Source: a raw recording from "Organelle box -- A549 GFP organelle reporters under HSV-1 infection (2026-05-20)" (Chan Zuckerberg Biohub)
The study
Live A549 human lung adenocarcinoma cells, each well carrying one of eight GFP-tagged organelle markers, are left uninfected or given mCherry-tagged herpes simplex virus 1 (HSV-1) at MOI 3 and imaged on a spinning-disk confocal.

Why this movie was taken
It is one of 16 infected fields (well B4) filmed with this marker; 9 uninfected fields (well A4) are the control. The collection records organelles, cell shape, nuclei and virus signal together over time. Nobody chose this field for what it shows. Top left: GFP-VPS35, marking retromer/endosomes, as a maximum projection that may not span the cells' whole depth. Top right: label-free phase, one plane, reconstructed from brightfield. Bottom left: the virus's mCherry, which reports infected cells, one plane. Bottom right: Hoechst (DNA), one plane. There are 8 frames, at 0, 3, 6, 9, 12, 15, 18 and 21 h after virus was added; 0.349 µm per pixel. Cells can move, divide or detach unseen between frames. Fluorescence is shown at fixed contrast with gamma 0.7, and the brightest parts can saturate. Bleaching, drift and focus are not corrected. Fields of one well may overlap and are not independent replicates.

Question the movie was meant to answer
Do the VPS35 signal, the cells, their nuclei and the viral mCherry signal change over 21 h after HSV-1 is added, and if so when and in which cells?

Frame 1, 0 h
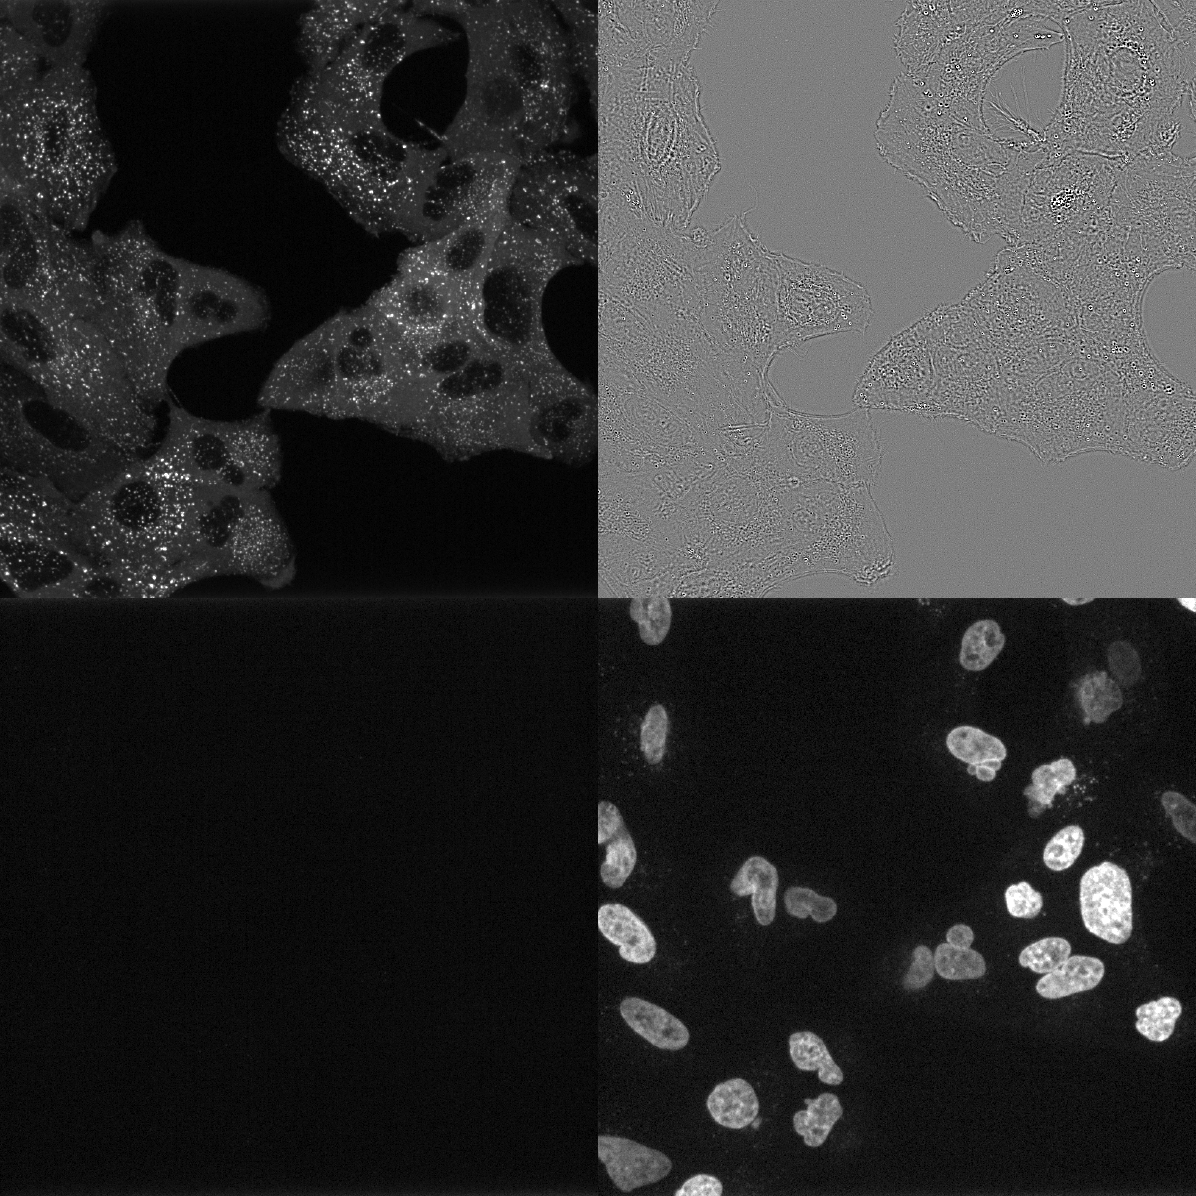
These A549 cells are sorting endosomal cargo normally, with no sign yet of infection. VPS35 is the core of retromer, which, in other cells, coats endosomal membranes and retrieves receptors to the Golgi or the plasma membrane before they reach the lysosome. GFP-VPS35 sits on many discrete puncta, most likely endosomes, over a dimmer cytosolic pool and is largely excluded from nuclei. Puncta are denser and brighter in some cells than others, so expression or endosome load varies before the virus acts.

The cells form flat, adherent sheets with open gaps and thin fibres at some free edges. Hoechst shows textured interphase nuclei, but several are lobed, budded or accompanied by small satellite bodies. Because they are present at 0 h, such shapes cannot later count as viral damage on their own.

HSV-1 is known to deliver its genome to the nucleus, replicate there, and acquire its final envelope from cytoplasmic membranes of Golgi or endosomal origin, so retromer traffic could plausibly be disturbed. At MOI 3, random delivery would reach about 95% of cells, though not synchronously. No mCherry rises above background, as expected before viral expression; this does not show which cells have taken up virus.

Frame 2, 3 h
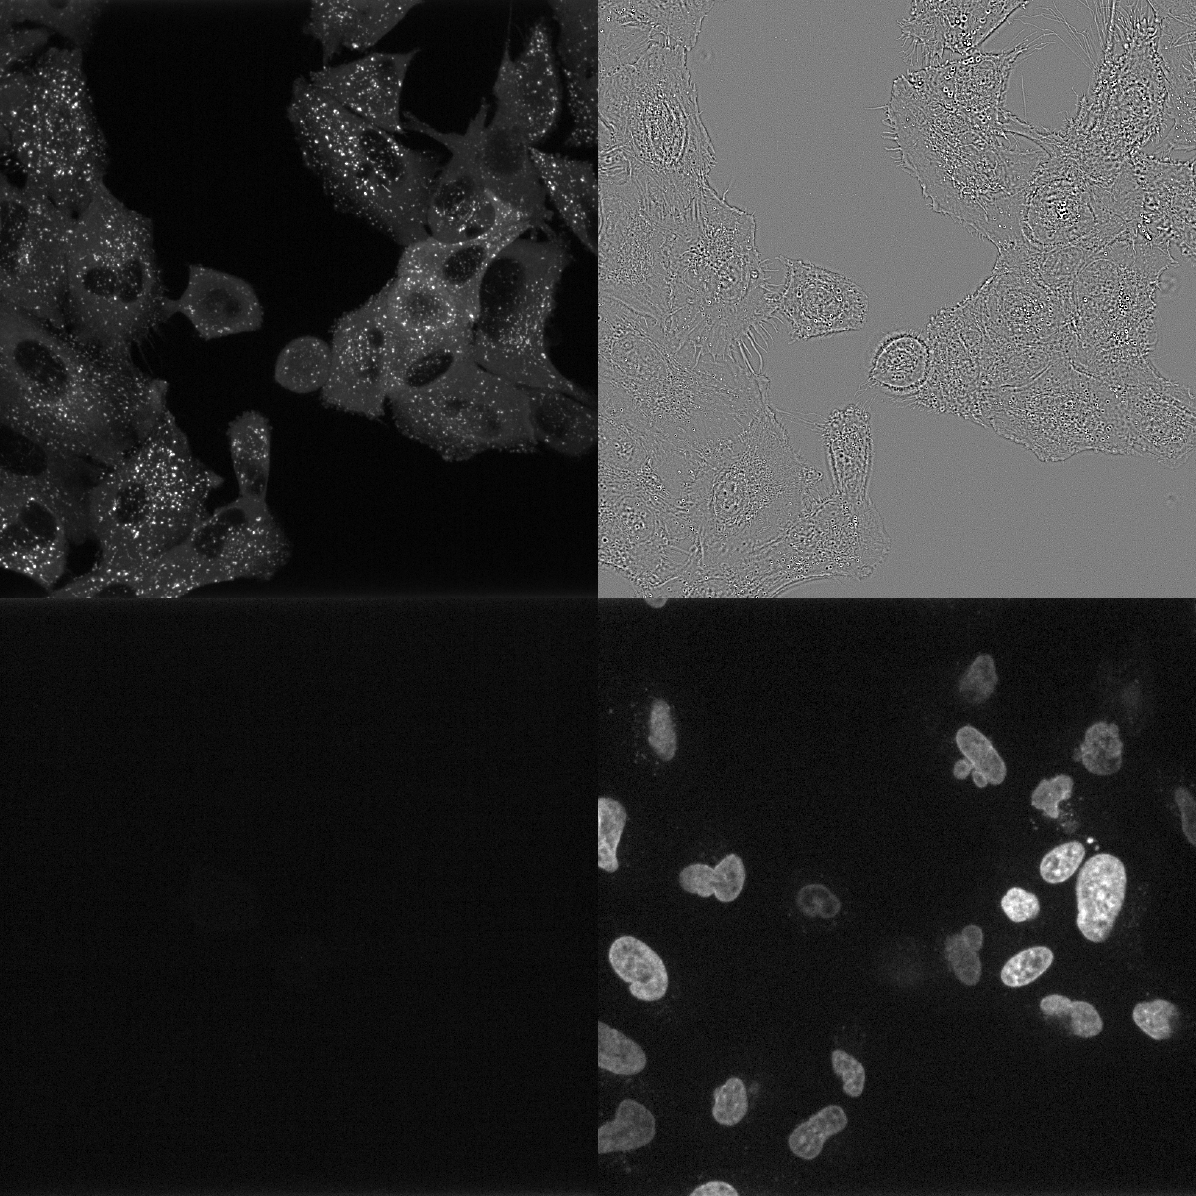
Several cells are pulling in and loosening from their neighbours, while most still hold VPS35 on discrete endosome-like puncta. Cells now cover about 54% of the field, down from 61%, whereas uninfected sheets spread over the same hours, so ordinary motility is a less likely cause. One cell at the edge of the left group now stands nearly alone, another below it has narrowed to a column, and the tip cell of the right group has rounded up. Fibres left along withdrawn margins fit contraction with loss of adhesion. An early viral product could act here, since cytoplasmic ICP0 is known to dismantle microtubules in other infected cells (PMC2882321), but nothing in the movie reports it.

The isolated cell is the best candidate for early infection: its Hoechst has dimmed by more than half, against about a quarter for nuclei generally, and has concentrated toward the nuclear rim, as when viral replication compartments displace chromatin. Its VPS35 puncta were already sparse at 0 h and have hardly changed in density, so retromer loss is not evident yet. It and the rounded cell show a barely perceptible mCherry haze, the only two cells that do. The rounded cell's nucleus is blurred, probably out of the plane, so mitosis remains possible. Most other nuclei keep their texture, so any response is uneven.

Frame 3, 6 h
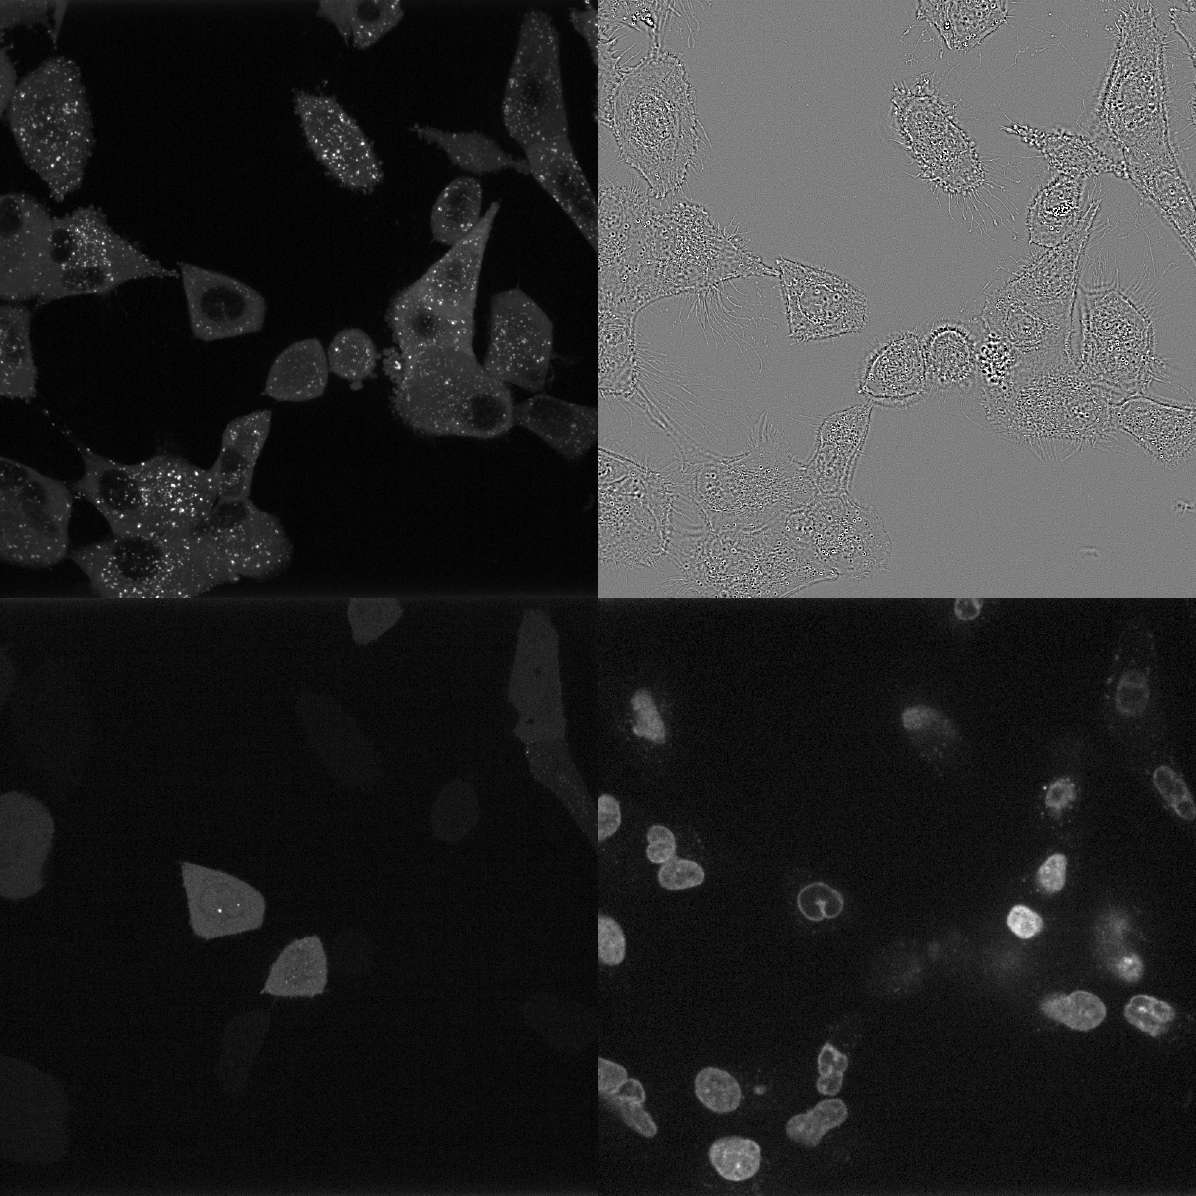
The sheet collapses in these three hours, before most cells show much viral protein. Cells fall from about 54% to 34% of the field with a similar number of nuclei, so they have mainly contracted rather than left, and both groups have broken into cells trailing retraction fibres. Uninfected fields kept spreading, so this goes with the virus-treated well; cells without clear mCherry contract too, suggesting a response that precedes detectable reporter.

Viral expression is now unmistakable but staggered. The isolated cell and the formerly rounded cell beside it lead in mCherry, several others are dim and many remain near background. This supports infection in both and makes mitosis a less likely cause of the earlier rounding; the second cell has partly respread, but its nucleus is still out of plane.

In the isolated cell, DNA stain is now a thin rim with one inward fold around an emptied interior, which already holds two tiny mCherry foci. Expanding replication compartments are known to push host chromatin outward like this. Similar rims in mCherry-positive cells at the top and upper right, and in the dim column cell, suggest the same process at different stages.

One cell at the right group's edge looks fragmented, probably dying. VPS35 puncta are sparse in the two brightest cells, fitting lost endosomal recruitment, but the lower group keeps many. One spindle-shaped cell is diffuse without clear mCherry, so the link is imperfect.

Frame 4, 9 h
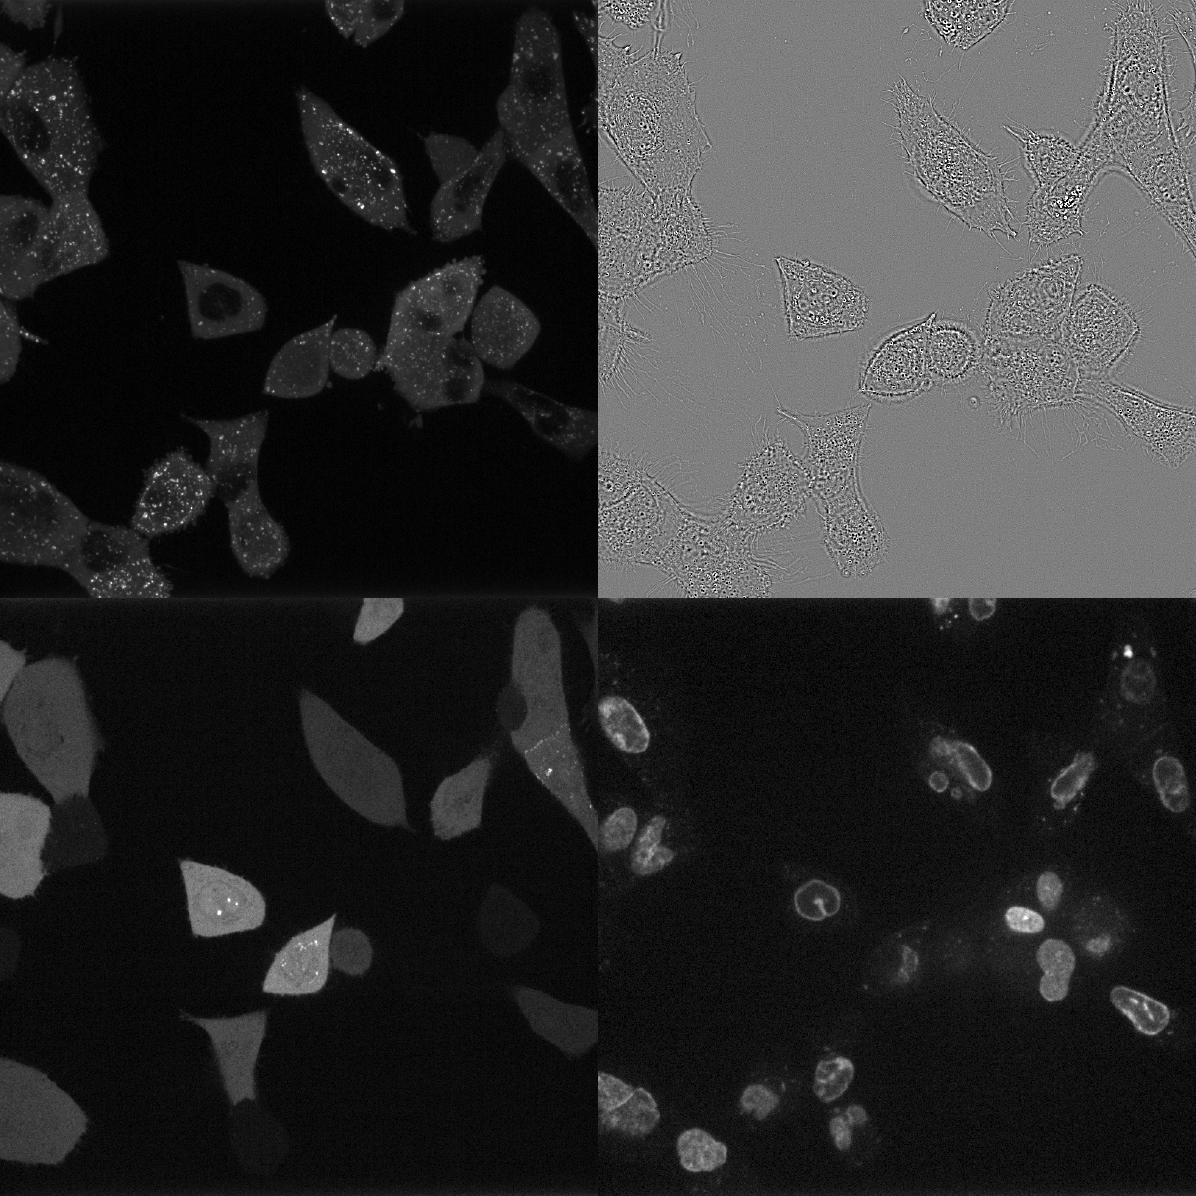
Viral gene expression has spread through most of the field in three hours, with its stagger preserved: the two leading cells remain among the brightest, and the upper-left cells, the lone upper cell and the column cell have climbed from near background. This fits one inoculum running at different speeds; in Vero cells onset differed by more than 3 h even at MOI 5 (PMC5671993). Spread from early producers cannot be excluded for the latest cells.

In the isolated cell the tiny nuclear mCherry foci of 6 h are now about three and brighter, and its neighbour has many around its nucleus. The upper-right pair carries a beaded mCherry line along its shared border. These may be viral assemblies, and the border beads could be virions, which HSV-1 is known to deliver to cell junctions (PMC8704881), but the tagged protein is not named. Newly positive cells, including the lone upper cell and the one at the lower right, now show rimmed Hoechst, supporting chromatin displacement.

VPS35 loss lags or varies: the lone upper cell keeps bright puncta despite clear mCherry, as does the upper-left cell. The mCherry-negative lower cell is richly punctate. Contraction is not one-way, since the lone cell has respread from about 680 to 1,010 µm²; the fragmented cell has gone, leaving only debris.

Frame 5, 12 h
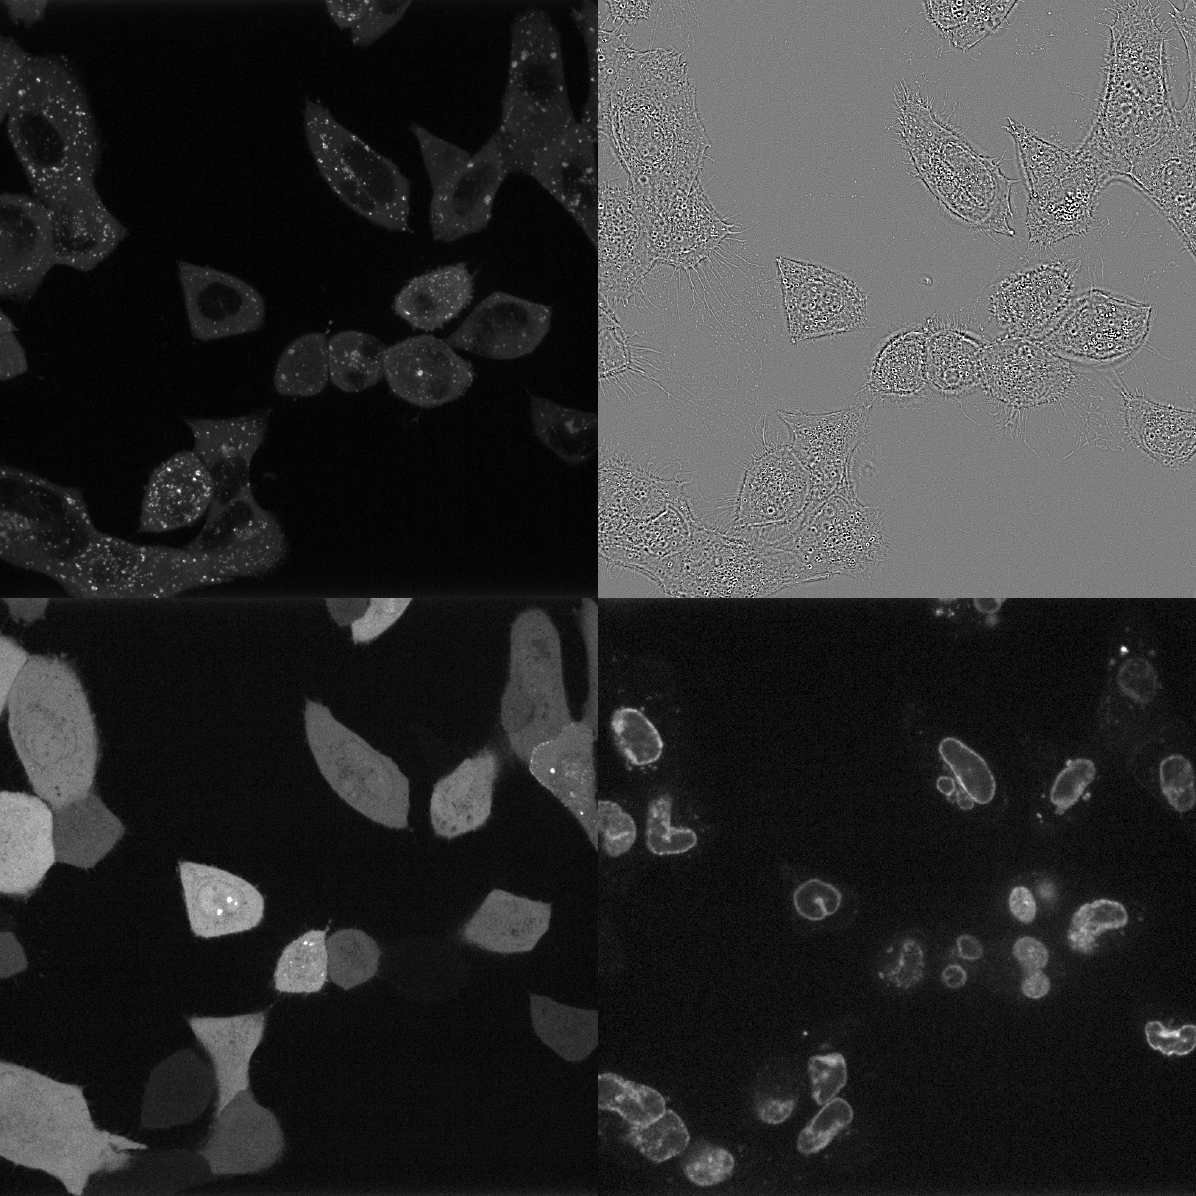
Late-starting cells are now catching up, and chromatin displacement broadly follows viral expression cell by cell. The right group's polygonal cell has climbed from faint to clear mCherry, and its VPS35 has gone from punctate to mostly diffuse, the clearest paired change so far. Its nucleus, blurred and out of plane at 9 h, is now seen as a bright curved rim, so when that rim formed is unknown. The lone upper cell's nucleus and its small satellite bodies are now clean rims, as is the L-shaped nucleus on the left. The two right-group cells nearest background keep filled nuclei, so chromatin change tracks infection stage.

VPS35 redistribution is looser: the lone upper cell keeps bright puncta, and the richly punctate lower cell is now faintly mCherry-positive without losing them. Secondary spread could contribute to the latest cells.

The isolated cell's three nuclear foci persist, brighter and larger, probably stable viral protein assemblies. Its neighbour has contracted, and the right group has split apart, while lower cells have spread, so shape still does not follow mCherry alone.

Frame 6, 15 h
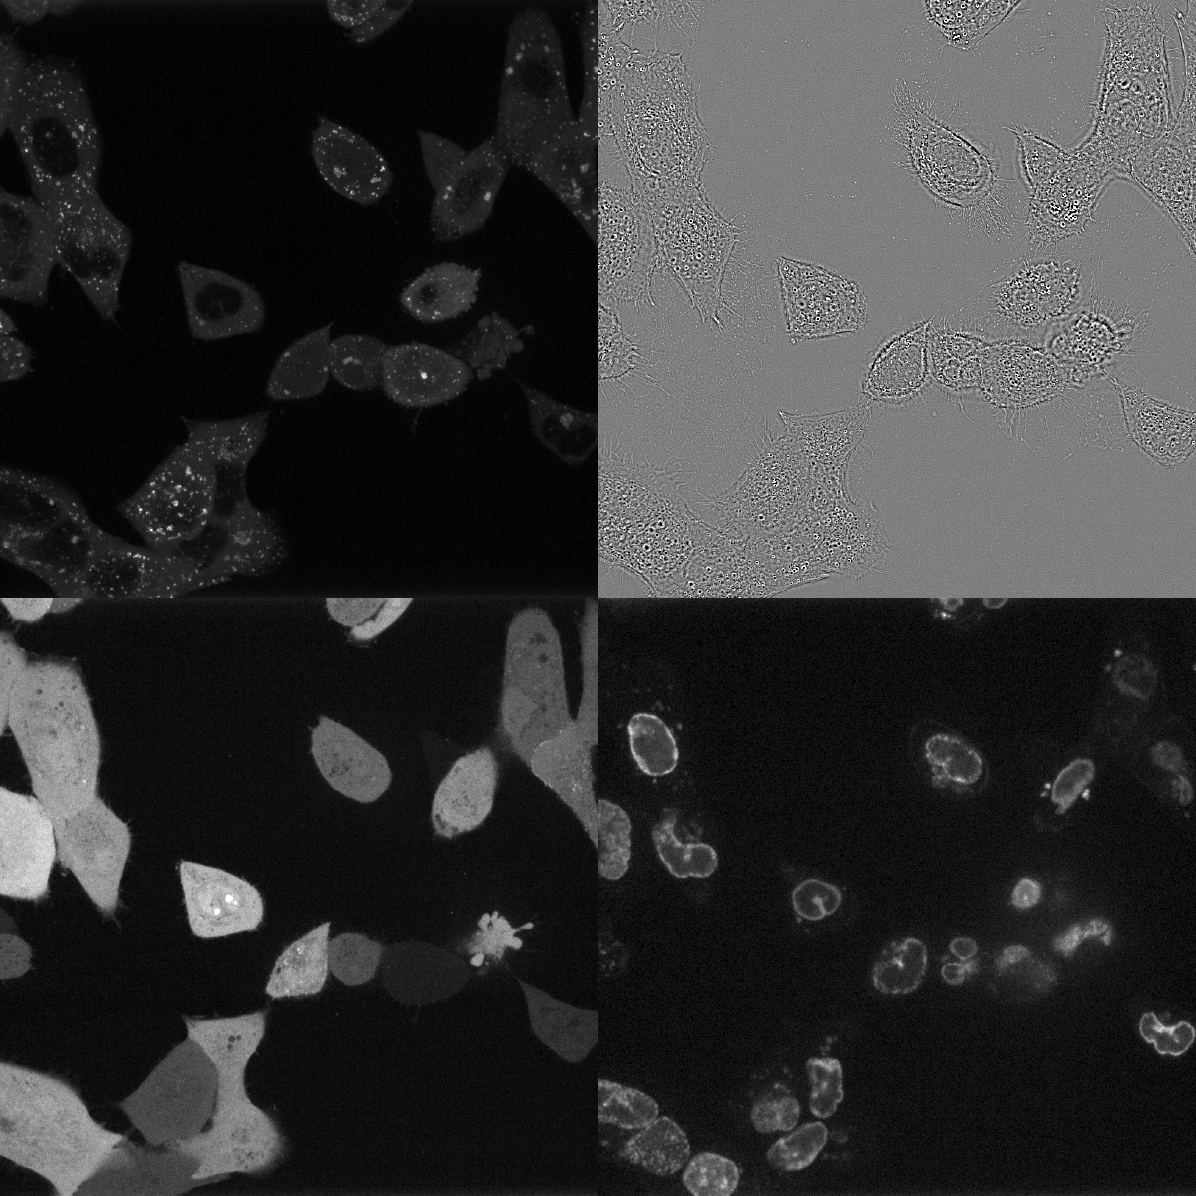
The infection has turned destructive in one cell while later cells are still increasing viral expression. The right group's polygonal cell, intact with a rimmed nucleus at 12 h, has collapsed into blebs around crumpled DNA. Its blebs retain mCherry, so its membrane has probably not fully ruptured; this looks more like contractile, apoptosis-like death than simple lysis. The brighter isolated cell keeps its shape, rim and enlarging nuclear foci, so mCherry level alone does not predict death.

The richly punctate lower cell has risen to moderate mCherry and spread, yet keeps abundant VPS35 puncta of unchanged size and a largely filled nucleus. The large right-group cell has become more clearly, though still faintly, positive, while the cell above it remains near background. The column cell and its lower-right neighbour, sharply different at 12 h, now match in mCherry and their border has disappeared; the later cell's faster rise is enough to explain this.

The lone upper cell has contracted from about 910 to 580 µm², leaving retraction fibres; it keeps about as many VPS35 spots of similar size, packed closer together and partly clustered. Retromer therefore behaves differently between cells rather than uniformly dispersing. The isolated cell's neighbour has re-elongated, and its rimmed nucleus is now in plane.

